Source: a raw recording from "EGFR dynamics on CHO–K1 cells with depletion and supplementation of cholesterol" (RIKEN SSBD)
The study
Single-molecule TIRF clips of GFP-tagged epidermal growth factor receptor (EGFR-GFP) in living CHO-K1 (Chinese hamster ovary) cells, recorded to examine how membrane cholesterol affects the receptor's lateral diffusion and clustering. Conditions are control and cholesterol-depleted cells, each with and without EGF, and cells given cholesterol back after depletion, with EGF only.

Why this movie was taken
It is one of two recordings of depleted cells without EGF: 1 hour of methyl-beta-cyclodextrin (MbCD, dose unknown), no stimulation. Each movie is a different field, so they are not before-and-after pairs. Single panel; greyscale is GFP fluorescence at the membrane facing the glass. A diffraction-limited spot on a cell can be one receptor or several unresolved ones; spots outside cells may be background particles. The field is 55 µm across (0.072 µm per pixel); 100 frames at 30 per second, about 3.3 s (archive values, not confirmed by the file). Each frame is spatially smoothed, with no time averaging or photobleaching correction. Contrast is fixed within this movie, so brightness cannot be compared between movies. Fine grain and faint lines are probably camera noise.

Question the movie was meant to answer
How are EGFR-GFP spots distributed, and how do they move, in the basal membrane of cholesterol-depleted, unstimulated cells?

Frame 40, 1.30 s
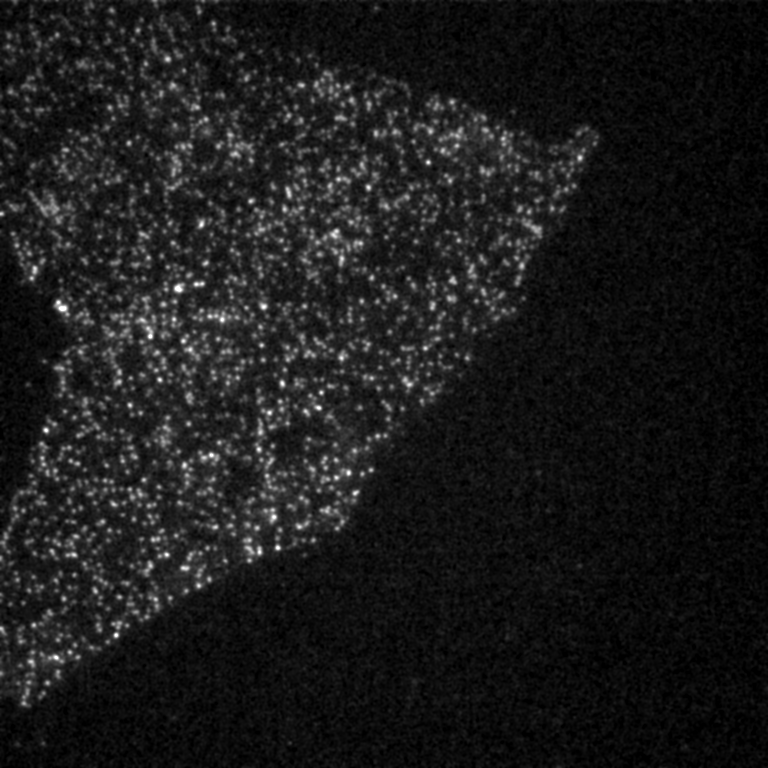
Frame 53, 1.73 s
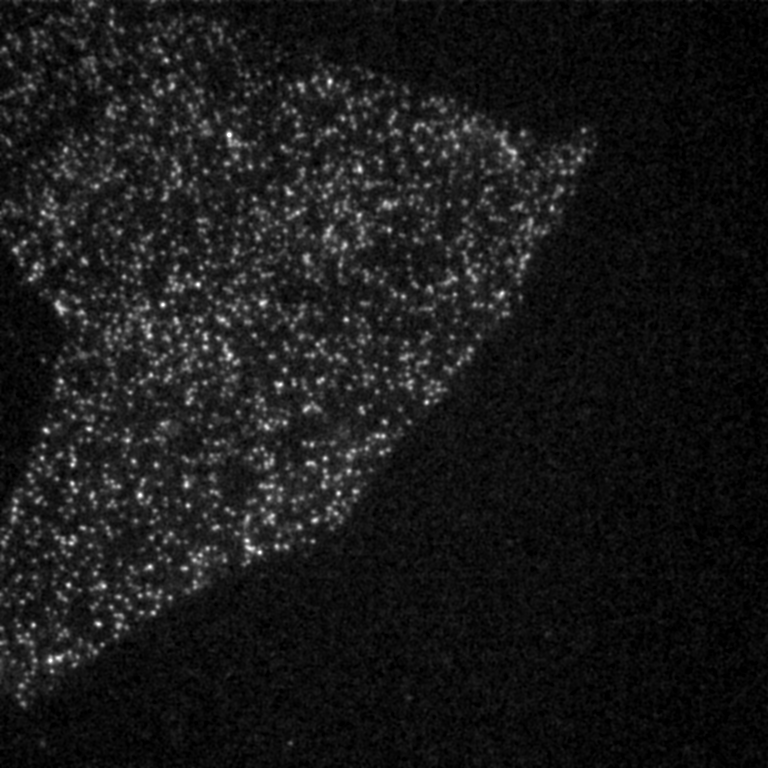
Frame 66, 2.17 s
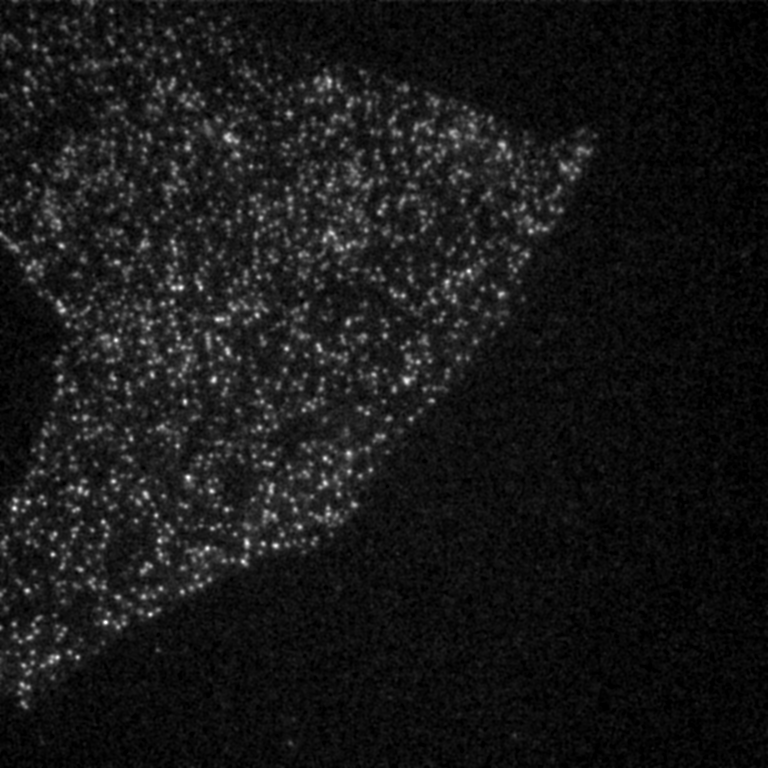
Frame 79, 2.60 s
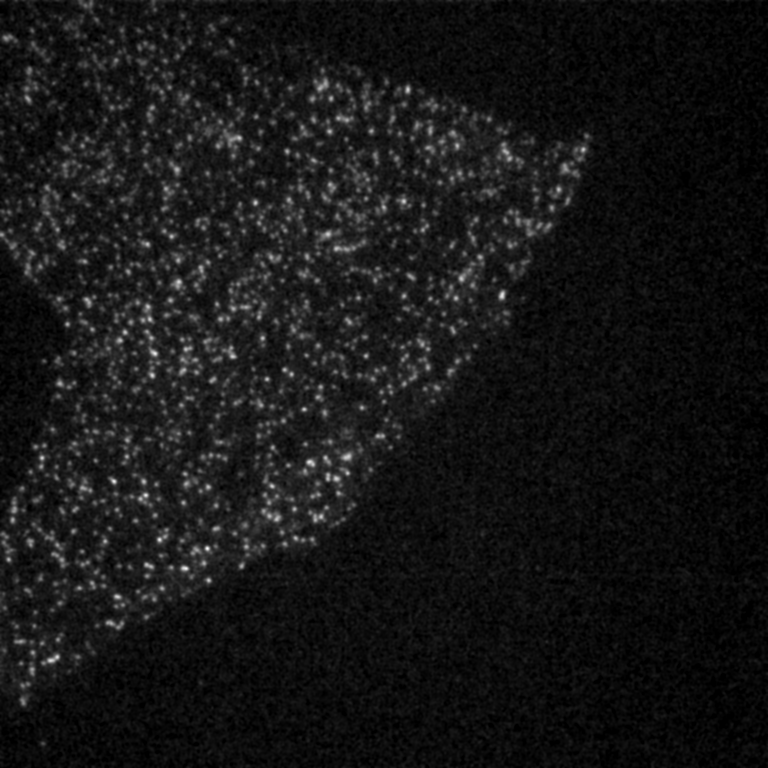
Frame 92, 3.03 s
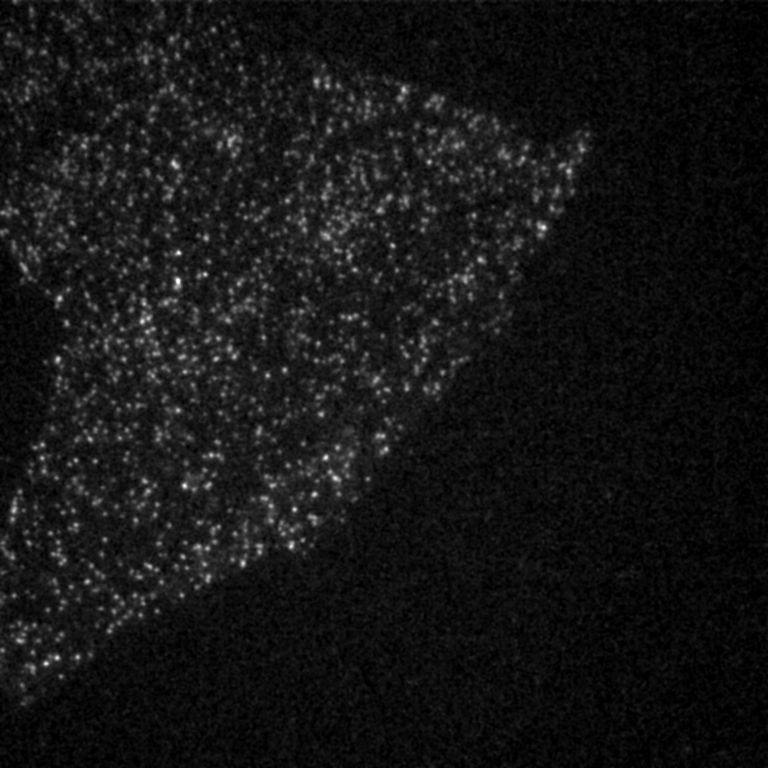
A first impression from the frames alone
Fixed linear array of EGFR-GFP running inward from the lower margin for about 2.3 s. Seen: a chain or hazy streak of spots, roughly 2 µm long and nearly perpendicular to the margin, recurs in the same place in many sampled close-ups. It is faint near 0.93-1.20 s, sharp at 1.50-1.77 s, and visible again at 2.17, 2.80-3.10 and 3.30 s. Individual spots along it change while the line keeps its position. Note 5 mentions only a held spot at its foot. Inference: an oriented structure that outlives its receptors could be a membrane fold, the base of a retraction fibre, an elongated adhesion, or cortical bundles that align receptors. A fixed line is harder to attribute to slow relaxation of chance crowding than a round patch is.

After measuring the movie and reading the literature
Receptor row is probably a chance alignment
A short row of glowing receptors does stay near one cell's lower edge for over two seconds, but nearly half its light comes from five almost stationary receptor tracks, and rows as good occur elsewhere in this cell, in the other five movies and after receptor positions are shuffled.

EGF receptors in an unstimulated cell mostly wander, but some stay put for seconds. Does a short row of receptors at the lower edge of one cholesterol-depleted cell mark a hidden linear structure? That needs a membrane, actin or adhesion marker, which these movies lack, so any cause is untested. The count is one row in one cell.

What is seen. The row is there: about 3 µm of beads running inward from the edge, in single frames and in time averages. Contrast over its flanks rises from about 1.2 to 2.4 near two seconds, beginning before frame 29. Five of 21 tracks there are nearly stationary and carry 46% of the signal; the rest wander or pass. 'Fixed' is loose: its middle moves about 0.25 µm and its foot wanders, without stage drift.

Does it need a structure? Receptors step equally along and across the row. Remove the nearly stationary tracks and the place becomes ordinary: 34% of 35 shuffles match it. When every track is displaced by up to 1.4 µm, the cell always contains a line at least as good (22/22, 28/28 and, at 0.7 µm, 23/23). Rows of equal contrast occur at six other sites in this movie and in five of five other movies, though equally even ones are rare.

What goes against chance. In a corridor drawn on the row, 21 tracks were found against 8 expected (0/300). A harsh 5 px exclusion gave fewer unbroken lines than observed; the 3 px version, whose spread matches the data, was borderline (P 0.07 and 0.13). With stationary tracks removed, the strongest line in the cell, not this row, beat all 35 shuffles, so receptors are not random at about 1 µm. The synthetic test is weak for sparse lines.

Could processing make it? Averaging favours held spots and can join beads, and smoothing blurs gaps, but single frames show the row. Picking place and frames by eye is the larger bias.

Literature. The record reports nothing like this and no source paper was found. The nearest paper opened, PMC4648588, already describes immobile unstimulated EGFR; PMC11217499 explains apparent clustering by membrane folds. Only the arrangement in a row is left, and it is not shown to exceed chance.

Judgement (inference). Chance alignment of held receptors in a crowded margin is most likely (about 65%); membrane geometry is the main rival (about 25%).

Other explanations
1. Membrane geometry (fold, ruffle, fibre base, edge contact) holding extra membrane: about 25%, inferred. For: haze along the row in the late median, many distinct visitors, similar leftward shift of the y540 and y547 spots, non-random strong line elsewhere among mobile receptors, a smooth streak in a control cell. Against: beaded, isotropic steps, nothing special after tight tracks are removed. Untested: no membrane dye.
2. Actin bundle or elongated adhesion: about 7%. For: held spots in a row running inward. Against: isotropic steps (not decisive for held receptors). Untested: no actin or paxillin channel.
3. Camera column pattern, drift, splicing: about 1%. The row curves, shifts with its spots and ends at the cell edge.
4. Cholesterol-depletion effect: about 2%. Equal-contrast rows occur in both control movies; no rate comparison is possible.
Slow relaxation of chance crowding is part of the main explanation.

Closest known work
Nearest: PMC4648588 (opened, passages). Same: EGFR alternates between free, confined and immobile states, immobile for about 1 s, and aggregates in coated pits without needing ligand. Differs: MCF-7, no row described in passages read. Left as new: only the arrangement of such spots in one row, not shown to exceed chance.
PMC11217499 (opened, passages): folds, ruffles and a collapsed filopodium make membrane proteins look clustered; a membrane marker separates this. Same: the geometry rival. Differs: other proteins, SMLM.
PMC2518865 (opened, passages): near one-dimensional and directed motion of bound particles on filopodia and retraction fibres. Differs: here steps are isotropic and inside the cell.
PMC10170156 (opened, passages): unliganded EGFR confined in tetraspanin nanodomains; mentions directed EGFR movement on filopodia. No row in passages read.
PMC6076334 (opened, passages): EGFR-GFP tracking in CHO-K1.
PMC11548882 (opened, passages): immobile EGFR fraction in CHO-K1 before EGF.
PMC8907216 (not opened): receptor nanotopography.

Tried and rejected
- Sliding along the line (seen in the a check kymograph): step variances equal along and across.
- Rigid moving structure: shifts are not uniform, the foot wanders.
- Corridor significance (0/300): the corridor was drawn on the feature; lines of equal count occur in 60/60 shuffled cells.
- 'Removing held receptors removes the line' as first stated: partly circular because that cut also removes slow wanderers. Rerun with only tight tracks removed: still weak, but not gone (2.3% rank).
- Synthetic control: 7-10 spots per frame score 2.1-5.6, 4 spots 0.9-2.3, this row 1.83. The test sees a dense line but is weak for a sparse one, so a negative does not exclude a sparse structure.
- Averaging or processing as sole cause: the row is seen in single frames. Averaging does emphasise held spots and can join them into an apparent line; the Gaussian smoothing (sigma 1.2 px) blurs neighbouring beads but cannot align spots. Choosing frames and place by eye is the main excerpting bias.

